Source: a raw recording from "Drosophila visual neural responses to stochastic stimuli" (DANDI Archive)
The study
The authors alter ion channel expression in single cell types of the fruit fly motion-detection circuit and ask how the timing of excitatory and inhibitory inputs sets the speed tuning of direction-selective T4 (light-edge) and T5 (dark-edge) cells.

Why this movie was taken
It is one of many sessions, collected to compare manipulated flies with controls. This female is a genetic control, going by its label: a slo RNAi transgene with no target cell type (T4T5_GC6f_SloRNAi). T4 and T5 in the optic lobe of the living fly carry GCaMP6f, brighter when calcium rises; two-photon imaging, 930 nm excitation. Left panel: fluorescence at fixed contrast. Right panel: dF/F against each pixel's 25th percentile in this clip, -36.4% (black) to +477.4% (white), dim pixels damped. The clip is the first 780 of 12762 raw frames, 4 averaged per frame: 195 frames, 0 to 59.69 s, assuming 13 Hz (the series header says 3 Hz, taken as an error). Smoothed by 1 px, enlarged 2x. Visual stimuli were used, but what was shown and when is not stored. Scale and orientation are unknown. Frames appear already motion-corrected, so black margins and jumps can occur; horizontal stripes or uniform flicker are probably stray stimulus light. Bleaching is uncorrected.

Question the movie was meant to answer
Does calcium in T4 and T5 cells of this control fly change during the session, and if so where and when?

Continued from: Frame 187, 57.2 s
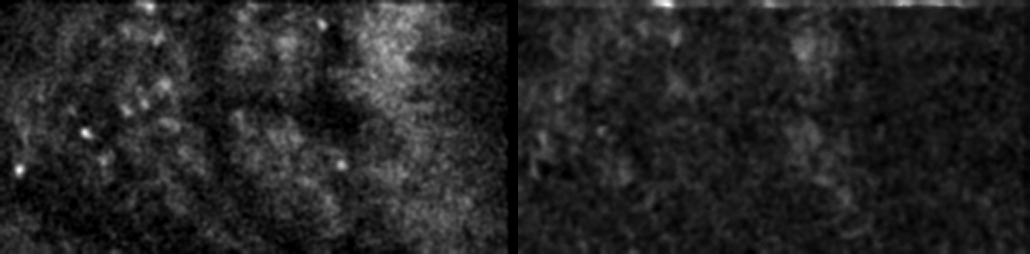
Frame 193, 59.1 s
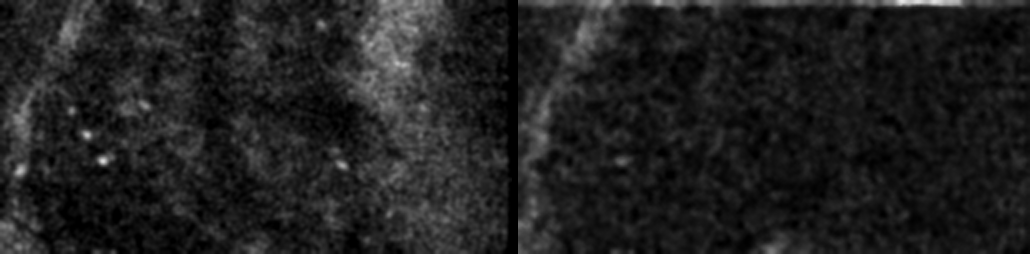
T4 and T5 cells between the gaps let their weak calcium rise fall to baseline while the far-side band brightens, again as it did 48 s earlier. The diffuse lift beside the gaps shrinks through 57.5 s and is essentially gone by 58.2 s; a small patch across the dark gap, raised at 57.8 s, fades too. Meanwhile the band, only faint at 57.5 s, becomes a continuous curved strip by 58.5 s and stays raised to 59.1 s.

The band followed a fading cluster in the same way at 9.8 to 11.1 s, and its pattern now matches that first pass closely. A response of processes in another layer, or in columns reached later by the same edge, explains this repeat better than slow focus drift, which has no reason to return on schedule. A brain movement tied to the stimulus remains possible, because several compact spots dim and others sharpen, but these do not repeat the changes of the first pass in any consistent way.

A faint patch at the lower margin at 59.1 s is too brief to call by itself. The broad band changes little.

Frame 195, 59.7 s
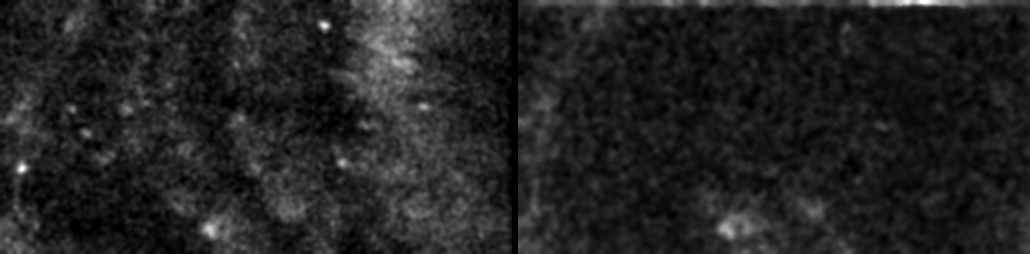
T4 and T5 cells at the tissue's lower end begin another local calcium rise just as the clip closes, in the same place as at 11.4 to 11.7 s. The faint patch at the lower margin, too brief to call at 59.1 s, brightens by 59.4 s; by 59.7 s two patches lie a little farther inward. The one toward the far side has a compact bright core in diffuse neuropil, perhaps a terminal among filling neurites, and the other is weaker.

The brighter patch and its fainter neighbour match those seen exactly 48 s earlier, so the second pass of the sequence now includes the start of its strongest wave. A moving edge is probably entering the same part of the retinotopic map again, though the clip ends before any travel can be followed.

The far-side band breaks up and mostly fades while compact spots near it dim and others sharpen, so some depth change may be added there. It cannot easily account for the new patches, which reappear where and when the repeat predicts. The broad band changes little in dF/F.

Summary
T4 and T5 neurons compute local motion direction by combining excitatory and inhibitory inputs with different delays. Depolarisation lets calcium in, which brightens GCaMP6f. With no target cell type, the slo RNAi should leave this tuning intact.

The cells were near baseline for much of the minute (about 3 to 8, 15 to 20, 26 to 32, 40 to 45 and 52 to 56 s). In between, calcium moved in order through small patches. A first rise from 8.0 s led into a wave at 11.4 to 13.2 s that crossed about half the tissue from the lower end toward the top edge, in two regions. A sparser episode at 20.6 to 25.2 s went the same way. From 32.3 s two regions advanced toward the top edge, and at 34.2 s a neighbouring strip between the gaps lit up and its activity ran to the lower end. Top-edge sites fired at 36.3 to 37.5 s. A wave then ran away from the top edge at 45.5 to 47.4 s, and lower sites fired at 48.6 to 49.5 s. From 56.0 s the sequence of 8.0 to 11.7 s returned, site by site, 48.0 s later. Edges crossing a retinotopic map would explain most of this.

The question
Yes, very probably: calcium changes in brief, local, repeatable episodes. They are clearest at 12.0 to 12.9, 24.0 to 24.9, 32.6 to 34.8, 36.6 to 37.2 and 46.8 s, against quiet tissue near 5, 28 and 54 s. They occur mainly between the dark gaps and in a partner region toward the far side. The broad band rises diffusely by about a quarter, as do label-poor gaps, but a patch in its upper part gains about 85% by 37 s. The 48 s repeat argues against chance or slow focus drift, and includes the far-side band and the 56 to 59 s rise; movement still affects single frames. Two other flies of this control genotype were active at closely similar times (correlation 0.72 and 0.76), though a fly from another control group was not.

An even background glow rises at about 8 to 13 and 32 to 37 s and falls at about 21 to 27 and 46 to 51 s, broadly alike across genotypes, so it is probably screen light. On that reading the first and third groups of responses are to bright edges, mainly T4, and the second and fourth to dark edges, mainly T5. This is inferred: the label does not separate the cells, and the clip cannot measure speed tuning or any slo effect.

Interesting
1. The activity of 56.0 to 59.7 s repeats that of 8.0 to 11.7 s in place and order. Very sure of the repeat, fairly sure that a 48 s stimulus cycle causes it. Test with the stimulus log and by averaging the rest of the session over cycles.

2. Between the gaps, two adjoining strips respond at different moments: the 32.9 and 34.2 s clusters share about a tenth of their area, while the 34.2 s one largely reuses the place active at 12.3 s, with travel in the opposite direction. Separate lobula plate layers would divide directions, since each T4/T5 subtype ends in its own layer, whereas dendrites lie in one layer each of medulla and lobula [PMC6361130]. Sure of the two strips, unsure of their identity. Test with single-direction edges and anatomical registration.

3. Two separate regions rise together and advance the same way (12.0 to 12.9 and 32.3 to 33.5 s), with thin processes between them. They could be dendrites and terminals of the same cells, or two layers sharing a map. Moderately sure of the pairing, unsure of its cause. Test with sparse labelling and receptive-field mapping.

